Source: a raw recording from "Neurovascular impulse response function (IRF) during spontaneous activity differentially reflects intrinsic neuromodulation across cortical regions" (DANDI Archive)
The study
The authors image the dorsal cortex of awake, head-fixed mice through cranial windows and ask how neuronal calcium, haemoglobin and release of norepinephrine or acetylcholine relate at rest, tracking arousal by pupil, whisking and body movement.

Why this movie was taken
It is one of many resting-state recordings, not chosen for its content; no stimulus or drug is listed. Female Thy1-jRGECO1a mouse with GRAB-ACh, windows over both hemispheres, anterior up (may be rotated or mirrored). Left: population neuronal calcium (jRGECO1a). Middle: acetylcholine (GRAB-ACh). Right: total haemoglobin, i.e. blood volume. All show the same field as change from each pixel's clip median; brighter is more. Black is outside the exposed cortex. Single cells are not resolved. 54 s, 181 frames, 0.3 s apart; in the middle and right panels every second frame is interpolated. Smoothed; fluorescence corrected for haemoglobin absorption, but vessel artefacts can remain; motion and bleaching uncorrected. Grey ranges: calcium -7.4 to +10.7%, GRAB -3.0 to +5.3%, haemoglobin -2.3 to +2.9 µM. No scale. Pupil (recording median 24% of eye diameter): 17-22% until 44 s, then 25-32%. Whisking and movement vary throughout.

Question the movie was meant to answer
How do spontaneous calcium, acetylcholine and blood volume vary over space and time, and does their relation depend on arousal?

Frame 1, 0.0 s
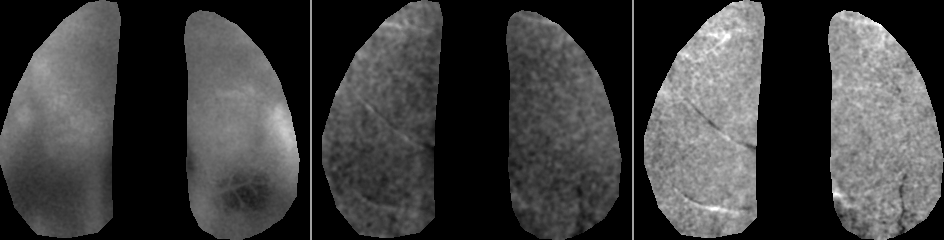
Beneath these windows, the excitatory neurons of both dorsal cortical hemispheres report their pooled calcium through jRGECO1a, much of it from dendrites and axons in the upper layers. Cholinergic axons, mainly from the basal forebrain, release acetylcholine that GRAB-ACh senses at the cell surface. Pial and penetrating vessels supply the tissue. In other work, local activity dilates arterioles so that blood volume rises about a second or so later, while acetylcholine climbs with arousal, whisking and locomotion. The recording asks how closely these three follow one another without a stimulus, and whether arousal changes their coupling.

The mouse begins in a fairly low-arousal state: its pupil is below the recording median, and acetylcholine lies below its clip median across most of both hemispheres, fitting weak cholinergic drive. Neuronal activity is regional rather than uniform. Posterior cortex, probably visual areas, is below its usual level on both sides, while central and anterior cortex sits near or slightly above it. One lateral patch, probably somatosensory, is clearly active in one hemisphere, with only a weak counterpart opposite. Blood volume is fairly even and modestly above its median, without matching that patch; it may reflect earlier activity, but one frame cannot show the lag. Sharp lines in the acetylcholine and haemoglobin maps follow vessels, so they are not evidence of local release.

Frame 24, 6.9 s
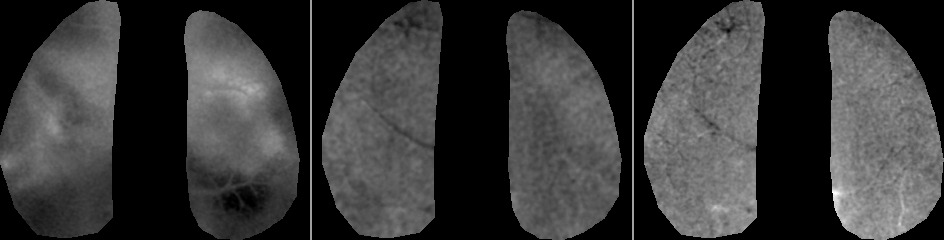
Populations of excitatory neurons switch between active and quiet phases within a few tenths of a second, area by area and once almost cortex-wide. In one hemisphere the lateral, probably somatosensory, patch goes from active to strongly suppressed by 2.4 s. Central cortex is quiet at 4.5 s, and at 5.1 s central medial and posterior, probably visual, cortex fall deeply silent on both sides, sparing only anterolateral cortex. By 5.4 s the same areas burst together. One posterior area is silent again from 6.0 to 6.9 s. Vessels stand out in these troughs because they contain no jRGECO1a, so the decline belongs to the tissue around them. With the pupil still small, this fits synchronised up- and down-like states, though that is inference.

Acetylcholine rises briefly around 1.2 s, is lowest at 3.0 s and ends near its start, without reproducing the calcium patches. Blood volume drops across both hemispheres by 1.8 s and recovers by 2.4 s, perhaps systemically. After lateral and anterolateral cortex of one hemisphere fires at 4.8 s, its blood volume stands above the rest at 5.4-6.0 s, an early hint of delayed local dilation.

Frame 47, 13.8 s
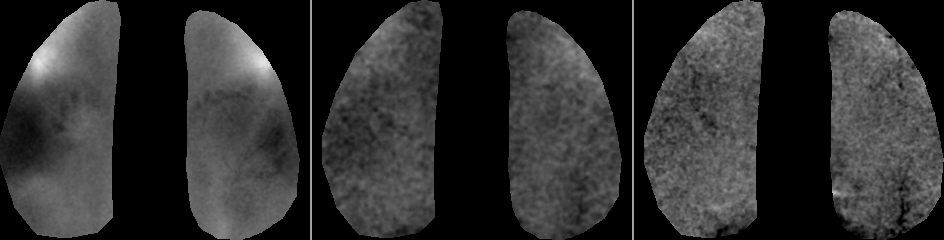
Excitatory populations keep exchanging active and quiet phases, now often in matching areas of the two hemispheres. Posterior, probably visual, cortex rebounds from its trough to strong activity on both sides by 8.1 s, together with central medial cortex, which is active again at 9.0-9.9 s. Both lateral, probably somatosensory, patches are active at 10.2 s but suppressed by 13.8 s, while a focus just in front of them lights up on both sides. Callosal links or shared thalamic drive would explain this symmetry. The anterior pair is perhaps orofacial sensorimotor cortex.

Acetylcholine rises in anteromedial cortex at 9.0 s, while blood volume stays near its median, and again at 11.4 s. Blood volume has already fallen by 10.2 s and stays low while acetylcholine is flat at 10.8 s, so the second rise is not simply its mirror image. Brief cholinergic release is therefore likely at both times.

After the 8.1 s burst, blood volume is 0.7-0.8 µM above the rest of cortex over one posterior area at 9.0-9.6 s, but not over the stronger burst opposite. Local coupling is suggested, though inconsistently.

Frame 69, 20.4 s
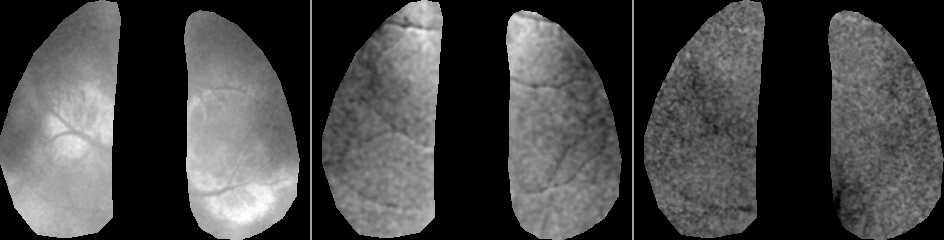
Local coupling between neurons and vessels becomes clear. The paired anterolateral foci stay active at 14.1 s, pause, fire again at 14.7 s and fade by 15.3 s. Blood volume over the same tissue is above the rest of cortex on both sides at 14.4 s and exceeds it by 1.2-1.5 µM at 15.0 s. This delay of roughly half a second to a second fits arteriole dilation.

Central medial and posterior, probably visual, cortex then burst on both sides at 15.3 s, and blood volume is raised cortex-wide at 15.6-16.2 s without favouring the burst sites. One posterior area is already deeply silent at 15.6 s. Central medial cortex, perhaps limb and trunk somatosensory, is active at 17.1 s and suppressed at 18.3 s. Broad troughs at 18.6 and 19.8 s end in a burst at 20.4 s, strongest in that posterior area.

Acetylcholine rises anteromedially together with blood volume at 15.6 s, then falls while blood volume stays high. By 20.4 s it climbs steeply, most anteromedially, while blood volume barely changes. Absorption by haemoglobin explains neither rise, so cholinergic release is favoured.

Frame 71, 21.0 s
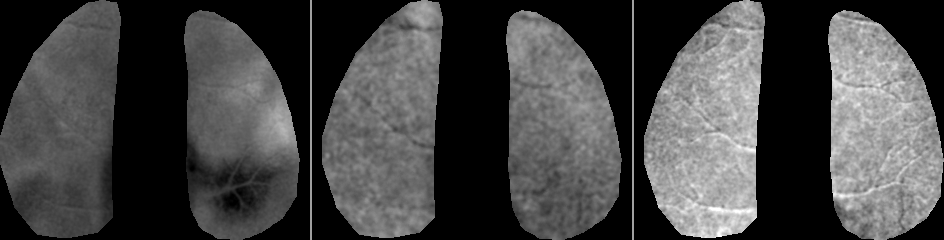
The excitatory population of one posterior, probably visual, area shuts down together: strong calcium at 20.4 s is back to its usual level by 20.7 s and deeply suppressed by 21.0 s. Central medial cortex, most active in the other hemisphere, also subsides to slightly below usual. Lateral, probably somatosensory, cortex is suppressed on both sides at 20.7 s, but activates in only one hemisphere by 21.0 s. Neighbouring areas thus move in opposite directions, favouring local up- and down-like switching over a global artefact.

Blood volume rises by about 1.5 µM across both hemispheres within 0.6 s of the widespread 20.4 s burst. Part of this may be dilation driven by that activity, but it is fast and does not favour the stronger posterior burst, so a systemic component is likely. That posterior area stays comparatively low, perhaps a delayed effect of its suppression at 19.8-20.1 s.

Acetylcholine falls mainly in anteromedial cortex and only slightly elsewhere. A cortex-wide rise in blood volume would not by itself produce so regional a fall, so fading cholinergic release is plausible.

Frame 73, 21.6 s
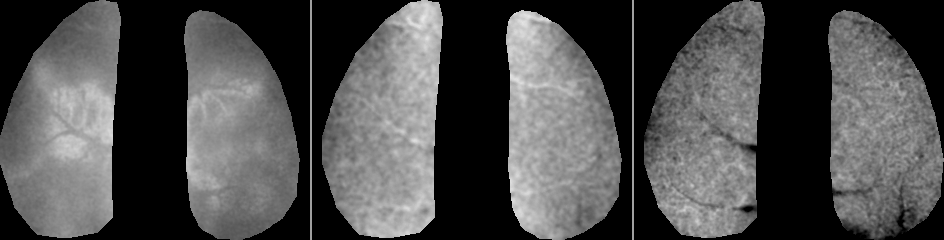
Excitatory activity passes from lateral to medial cortex and pairs up across the midline. The lateral, probably somatosensory, patch that was active on only one side at 21.0 s gains a weaker counterpart opposite by 21.3 s, so this asymmetry was partly a delay, as callosal or staggered thalamic drive could produce. Both then subside, and by 21.6 s central medial cortex, perhaps limb and trunk sensorimotor areas, activates on both sides, more strongly opposite the earlier posterior trough. Whisking followed by body movement could drive this order, but that is a guess. The deeply suppressed posterior population stays silent through 21.3 s, then recovers to near its usual level by 21.6 s, a down-like state of roughly half a second.

Acetylcholine rises broadly, most anteromedially, while blood volume falls everywhere and vessel contrast flips in both. A vascular fall this fast, alongside rising activity, is not neurovascular dilation; a systemic pulse or out-of-plane movement is more likely. Uncorrected absorption could add to the broad acetylcholine rise, but its anteromedial excess favours some cholinergic release.

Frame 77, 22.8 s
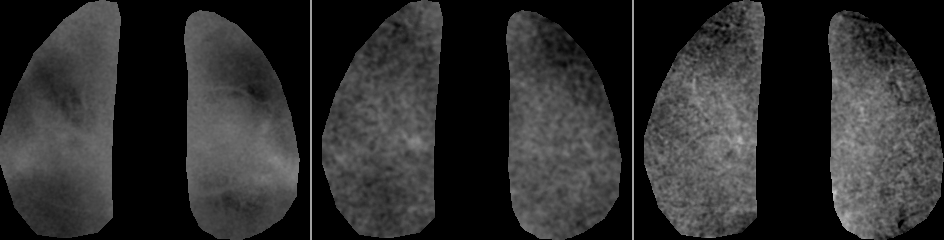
The central medial populations, perhaps limb and trunk sensorimotor cortex, burst together and then fall silent. Calcium peaks at 21.9 s, more strongly in one hemisphere, with unlabelled vessels dark against the active tissue. By 22.2 s activity has shrunk to paired posteromedial foci, and by 22.5 s it is nearly gone. The anterolateral part that was most active becomes suppressed by 22.8 s, as does similar tissue opposite. Adaptation or recruited inhibition could produce this overshoot. The posterior, probably visual, area that had been silent rebounds at 21.9 s, then sinks again. Lateral, probably somatosensory, cortex activates at 22.5 s, mainly in the hemisphere of that posterior area.

Acetylcholine falls steadily, lowest in anterior cortex. Blood volume recovers by 22.2 s and then, as the rest of cortex empties, stays 0.6-0.7 µM higher over central medial cortex on both sides at 22.8 s, about 0.9 s after the burst. This fits delayed local dilation, although the stronger burst gains no larger response. Anterior blood volume is low at 22.8 s too; residual absorption alone predicts the opposite, so weaker cholinergic drive is plausible there.

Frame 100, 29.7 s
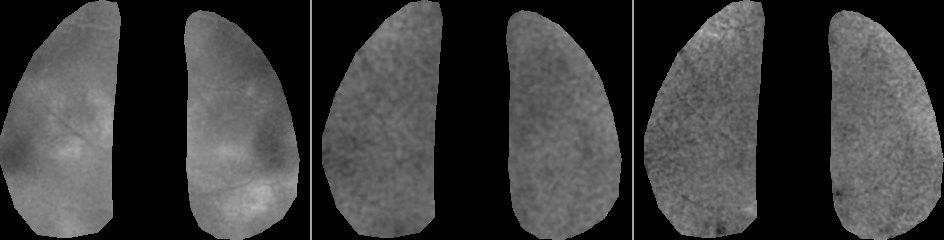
Excitatory populations fall into another deep paired silence, then return, twice within a second. Paired anterolateral foci activate at 24.0 s, central medial foci follow at 25.2 s, and much of cortex is active at 27.3 s. By 28.5 s central medial, perhaps limb and trunk, cortex is strongly suppressed on both sides, as is lateral cortex of one hemisphere, while anterolateral cortex is active opposite, so this is not global dimming. Central medial cortex recovers by 28.8 s, is suppressed again at 29.1 s and is near usual by 29.4 s. One posterior, probably visual, area repeatedly switches on and off. Small-pupil, down-like states remain the likely explanation.

Blood volume is raised over the anterolateral focus of one hemisphere at 24.6-25.2 s, and sits about 0.5 µM below the rest over the suppressed lateral patch at 28.8-29.4 s. Both fit local coupling delayed by roughly a second. The posterior trough leaves no clear imprint.

Acetylcholine rises broadly at 25.2 s without an opposite fall in blood volume, and both are lower by 26.4 s. That favours brief cholinergic release over residual absorption.

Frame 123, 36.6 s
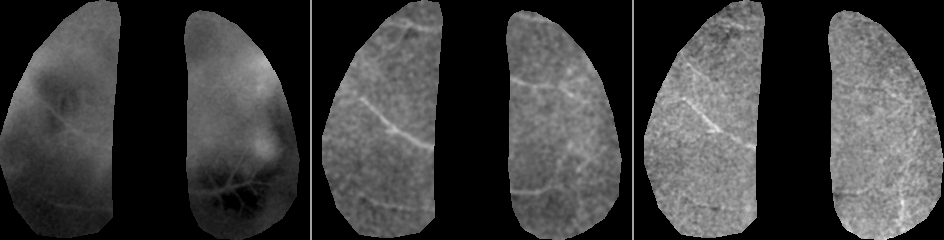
Visual and lateral somatosensory populations (both area names probable) partly take turns. Lateral, anteromedial and posterior cortex fire together at 30.6 s, and central medial cortex bursts at 31.2 s. Posterior cortex is silent on both sides at 31.8-32.4 s while one lateral patch is active. Posterior and lateral cortex then fire together at 33.6 s; by 33.9 s posterior and medial cortex are deeply silent on both sides while lateral cortex stays active. Posterior cortex is active again by 34.2 s and suppressed at 36.6 s. With the pupil still small, local up- and down-like states fit better than one cortex-wide cycle. The 33.9 s fall outpaces the published jRGECO1a half-decay of about 0.39 s (PMC4846379), so an artefact may add to its depth.

Blood volume is low at 33.6 s but strongly raised everywhere at 35.4-36.0 s. Renewed activity may contribute, but the rise does not favour posterior cortex, suggesting a systemic component.

Anteromedial acetylcholine peaks at 31.2 s, higher than before, in front of the central medial burst and without a rise in blood volume, favouring cholinergic release. Around 36 s its vessels brighten with those in the haemoglobin map, so overcorrected absorption probably contributes there.

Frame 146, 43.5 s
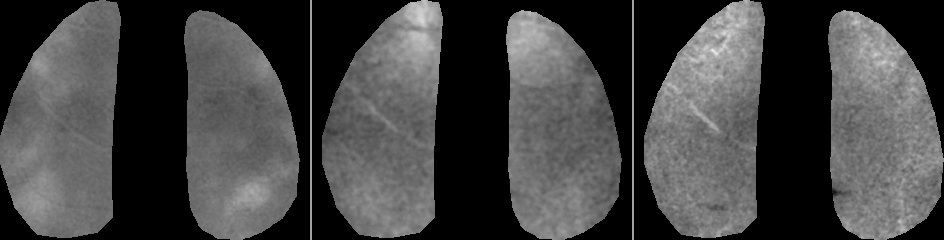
The cortex passes from large fluctuations into a brief lull. Anterolateral foci fire on both sides at 37.2 s and posterior, probably visual, cortex of one hemisphere at 37.5 s, before calcium sinks across most of both hemispheres at 38.4 s. The opposite posterior population then alternates, active at 38.7 and 39.6 s, silent at 39.0 and 41.1 s, and active at 42.3 s. Both lateral patches fire at 39.3 s. By 43.5 s calcium is much more even, with modest posterior patches.

Acetylcholine is lowest at 38.4 s, rises anteromedially at 39.6 s without a listed pupil change, and falls back. It rises anteromedially again between 42.6 and 43.2 s, just before the listed dilation. Basal forebrain activation with rising arousal would explain this; causation is a guess.

Blood volume over the posterior bursts is about 0.5 µM above the rest at 39.6-40.8 s, and over anterolateral activity of one hemisphere by 1.0 µM at 42.6 s, fitting delayed local dilation. Anteromedial blood volume hardly changes from 42.6 to 43.2 s, so absorption cannot explain the second acetylcholine rise.

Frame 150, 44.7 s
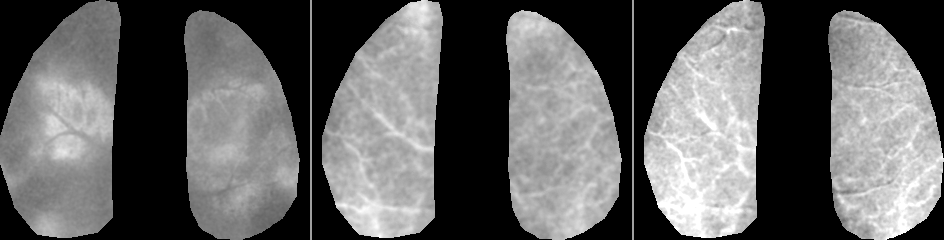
Excitatory populations burst together as the pupil begins to dilate. At 43.8 s posterior, probably visual, and central medial cortex, perhaps limb and trunk sensorimotor areas, activate on both sides while anterior cortex stays near its usual level. The central burst weakens by 44.4 s, then returns at 44.7 s, more strongly in one hemisphere, as posterior activity wanes. Movement with arousal could drive this, but that is a guess.

Blood volume climbs between 43.8 and 44.7 s, first along posterolateral vessels and then through branching vessels on both sides. This filling fits dilation after the burst, but over posterior cortex it is strongest opposite the brighter calcium focus, so a systemic arousal component is likely.

Acetylcholine is already raised anteromedially at 43.8 s, before most of that filling, favouring cholinergic release. It then spreads: by 44.4 s the rest of cortex has nearly caught up, and by 44.7 s the whole map is high. This later rise carries the same vessel tree, so overcorrected absorption probably contributes.

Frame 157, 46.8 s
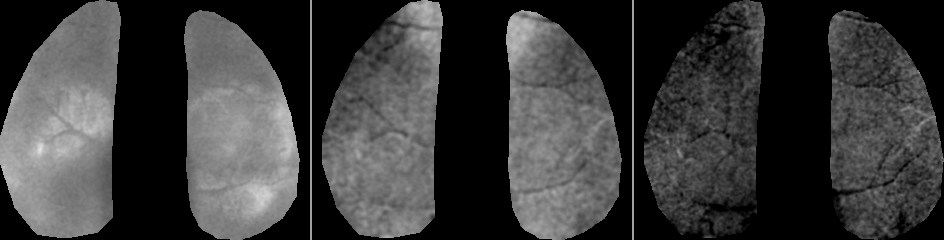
Acetylcholine surges in anteromedial cortex as the pupil continues to dilate, while cortical blood volume collapses. Acetylcholine is already raised across cortex at 45.0 s and peaks anteromedially on both sides at 46.2 s. By 46.8 s it has fallen over most of cortex but persists anteromedially. Because that fall and its regional remainder occur while blood volume stays uniformly low, residual absorption cannot explain them alone, favouring cholinergic release, probably from the basal forebrain.

Excitatory activity subsides to near its usual level by 45.3 s, without falling silent. One lateral, probably somatosensory, patch fires at 45.6 s, then central medial and posterior, probably visual, cortex burst on both sides at 46.2 and 46.5 s before fading.

Blood volume peaks at 45.0 s and is far below its median by 46.2 s. Arousal-linked noradrenergic constriction could contribute, but the drop is very fast. Sideways vessel displacement is small and explains paired edges better than a uniform fall, so a systemic change or out-of-plane movement is more likely. The new burst has no vascular response by 46.8 s, though it may be too early for one.

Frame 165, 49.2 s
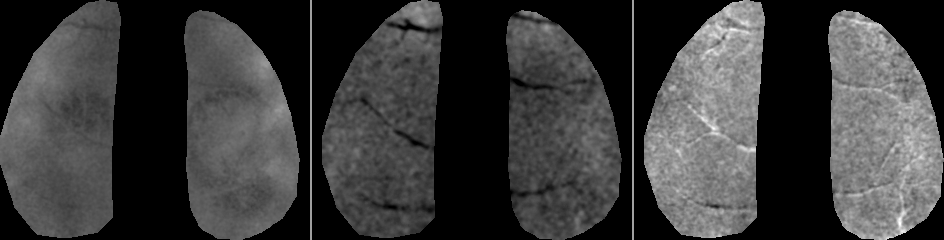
Arousal is still high, yet excitatory populations keep switching area by area. The posterior, probably visual, focus subsides by 47.1 s as lateral, probably somatosensory, cortex fires, most strongly in the same hemisphere, and is suppressed at 47.4 s. Both posterior areas are modestly active at 48.3 s while anterolateral cortex is suppressed on both sides, and central medial cortex follows on both sides at 48.6 s. By 48.9 s the posterior focus is quiet again, and by 49.2 s calcium is slightly low over most of cortex. Pupil dilation has therefore not abolished the fluctuations here.

Blood volume partly recovers by 47.4 s, about a second after the 46.2-46.5 s bursts but without favouring central medial cortex. It sags again across both hemispheres by 48.6 s, then surges everywhere by 49.2 s. Such uniform swings suggest a systemic or motion component.

The anteromedial acetylcholine surge fades by 47.4 s and returns at 48.6 s in that region only, although blood volume is low everywhere, favouring renewed release. It falls by 49.2 s as haemoglobin rises; opposite vessel contrast in the two maps then leaves residual absorption or motion as a contributor.

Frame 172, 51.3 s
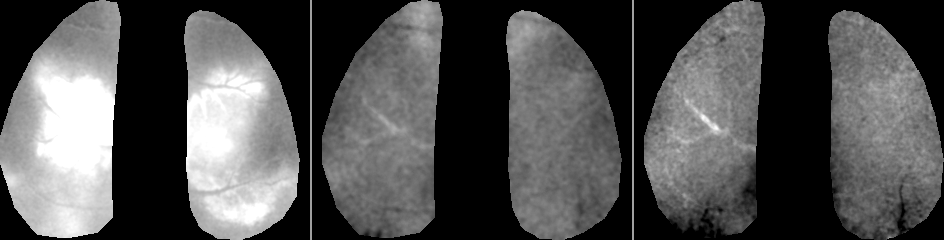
Excitatory populations erupt into the strongest burst so far, over central medial, perhaps limb and trunk sensorimotor, cortex on both sides. Calcium is near even at 51.0 s, apart from an anterolateral focus and its weaker counterpart, yet exceeds the display range by 51.3 s. Posterior cortex fires strongly on both sides too, while anterior cortex rises less. Synchronous thalamic or callosal drive at movement onset would fit, but that is a guess.

Earlier, both posterior, probably visual, areas are suppressed at 49.8-50.1 s, more deeply in one hemisphere, and largely recover by 50.7 s. Posterior blood volume falls below the rest of cortex by 50.4 s on both sides and stays low through 51.3 s. Delayed loss of drive would fit, but the fall is not larger on the more suppressed side, so a regional vascular change remains possible. The new burst has no clear vascular response yet.

Acetylcholine stays near its median until about 50.4 s and is slightly raised anteromedially by 51.0 s, just before the burst. That order would suit a cholinergic arousal signal, but the rise is small and acetylcholine is sampled only every 0.6 s.

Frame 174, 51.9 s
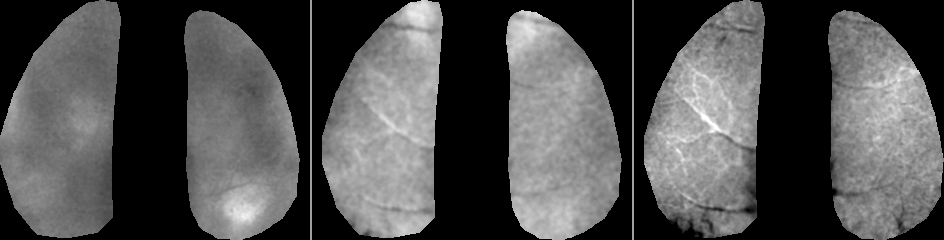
The central medial populations, perhaps limb and trunk sensorimotor cortex, stop firing almost as abruptly as they erupted. By 51.6 s the burst has shrunk to patches beside an unlabelled vessel in the stronger hemisphere and a fading area opposite. By 51.9 s both are near usual levels. This decline is about as fast as jRGECO1a is known to decay (half in roughly 0.39 s, PMC4846379), so firing probably ended nearly synchronously; recruited inhibition or adaptation could do this. The posterior, probably visual, population lags: it strengthens in one hemisphere at 51.6 s, then contracts to a focus there.

Blood volume rises centrally by 51.9 s and outlines branching vessels, most clearly in the hemisphere with the stronger burst. It has begun to rise there by 51.6 s, so its onset follows the burst by well under a second, fitting arteriole dilation, although flipping edges on other vessels indicate motion too. Posterior margins stay low.

Acetylcholine stays highest anteromedially, favouring cholinergic release with arousal. Its broad rise by 51.9 s carries the same vessel branches, so overcorrected absorption or motion probably contributes.

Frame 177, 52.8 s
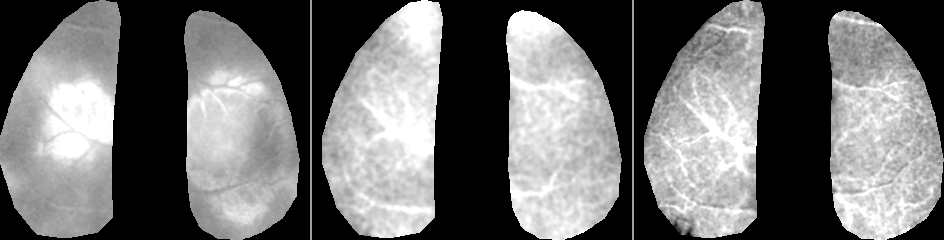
The central medial populations, perhaps limb and trunk sensorimotor cortex, fire in repeated bursts: calcium surges at 52.2 s, subsides by 52.5 s and exceeds the display range in one hemisphere at 52.8 s. With the 51.3 s eruption, bursts recur every 0.6-0.9 s, perhaps paced by limb movements, though this sampling could miss a faster rhythm. The opposite hemisphere joins more weakly, mostly anterolaterally beside a vessel.

Blood volume gives another clear sign of local coupling: filling spreads through the vessel tree over the stronger burst, where it is about 1 µM above the rest of cortex at 52.2 s, and reaches its medial trunk by 52.8 s, about 1.5 s after the first eruption. Opposite posterior vessels also fill, after that area's 51.6 s activity, while anterolateral tissue of the more active hemisphere stays low.

Acetylcholine climbs most anteromedially, although blood volume there is low at 52.2 s, favouring arousal-linked release. Its central rise follows the filling vessels, so overcorrected absorption probably contributes.

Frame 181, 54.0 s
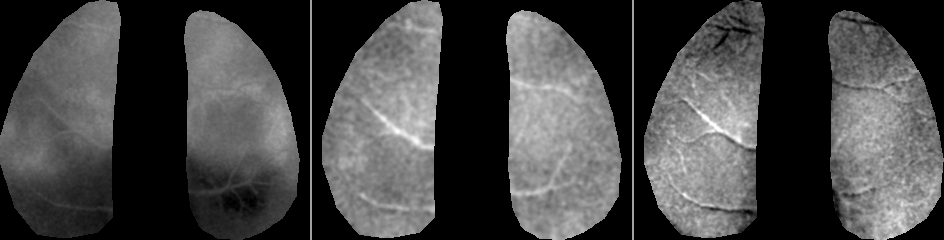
The burst run in central medial, perhaps limb and trunk sensorimotor, cortex ends. Calcium still exceeds the display range at 53.1 s, spreading posterolaterally in the stronger hemisphere, as opposite anterolateral and posterior populations strengthen. It then fades to its usual level over about 0.9 s with no further burst, a course that indicator decay could shape. Posterior, probably visual, cortex goes well below its usual level, first in the opposite hemisphere at 53.7 s and on both sides by 54.0 s, while lateral and anterior cortex is spared. Such regional silence fits recruited inhibition or a local down-like state, now with the pupil dilated.

Blood volume outlasts the calcium over the burst site, still about 1 µM above the rest of cortex at 54.0 s, supporting delayed local dilation, even as filling recedes toward the main vessel. Posterior filling also fades, too soon to reflect the new silence.

Acetylcholine falls broadly, losing most of its anteromedial excess. Anterior blood volume falls too, so residual absorption alone cannot explain this; waning cholinergic release is plausible, though shared vessel patterns keep overcorrection or motion possible.

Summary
Excitatory neurons in connected cortical areas fire and fall silent together. Their activity can dilate nearby arterioles, while basal forebrain axons supply acetylcholine, which usually rises with whisking and arousal (PMC10238096). Until about 42 s the mouse kept a small pupil and its neurons switched area by area, often within 0.3 s. Posterior, probably visual, cortex repeatedly fell deeply silent (for example 6.0-6.9, 15.6, 33.9, 36.6 s). Central medial cortex did so on both sides at 5.1 s, the deepest trough, and at 28.5 s. Matching areas were paired across the midline, consistent with callosal or shared thalamic drive. Acetylcholine rose briefly in anteromedial cortex several times with the pupil small (9.0, 20.4, 31.2 s), again from 43.2 s just before the listed dilation, and most strongly at 46.2 and 52.8 s. After dilation average calcium was higher and deep central silences were absent, but switching continued. Central medial cortex erupted at 51.3 s, burst again at 52.2 and 52.8 s, and faded by 54.0 s as posterior cortex fell silent.

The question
The movie answers this partly. Calcium varied locally and fast; acetylcholine broadly, most anteromedially; blood volume mixed local responses with hemisphere-wide swings. After the cortex-wide signal is removed, each area's blood volume followed its own calcium by about 0.6-0.9 s (r about 0.38; time-shifted controls at most 0.11). The clearest examples are 14.4-15.0, 22.8 and 51.6-54.0 s. This relation was similar with small and dilated pupil (about 0.33 and 0.4), even before the final bursts, so this one dilation shows no clear change. Cortex-wide acetylcholine rose and fell with cortex-wide calcium (r 0.7), but its anteromedial excess did not follow local calcium. In 2 s means, anteromedial acetylcholine followed whisking (r 0.7), also while the pupil was small. Vessel contrast in the acetylcholine and haemoglobin maps usually had the same sign, pointing to overcorrection or shared motion more than uncorrected absorption; fine local acetylcholine maps are therefore unreliable.

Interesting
1. Posterior cortex falls into sharply localised silence even with a dilated pupil (50.1, 54.0 s). This may be a local down-like state or inhibition during movement. The recurrence is clear; the mechanism is uncertain. Laminar recordings with eye and body tracking, plus thalamic or interneuron silencing, would separate these.

2. Central medial bursts recur every 0.6-0.9 s from 51.3 to 52.8 s, stronger in one hemisphere. They may follow stepping or grooming by the opposite limbs. I am fairly sure of the bursts but not of the rhythm, given three bursts, 0.3 s sampling and slow indicator decay. Faster imaging with paw tracking would test this.

3. Anteromedial acetylcholine peaks on both sides with the pupil small (20.4, 31.2 s) and dilated (46.2, 52.8 s), sometimes with little change in blood volume. Another recording of this mouse also varied most anteriorly. A distinct group of basal forebrain axons might favour this cortex, but sensor expression could also differ there. I am fairly confident in the pattern, not its source. Imaging cholinergic axon calcium and a non-binding GRAB mutant would test it.

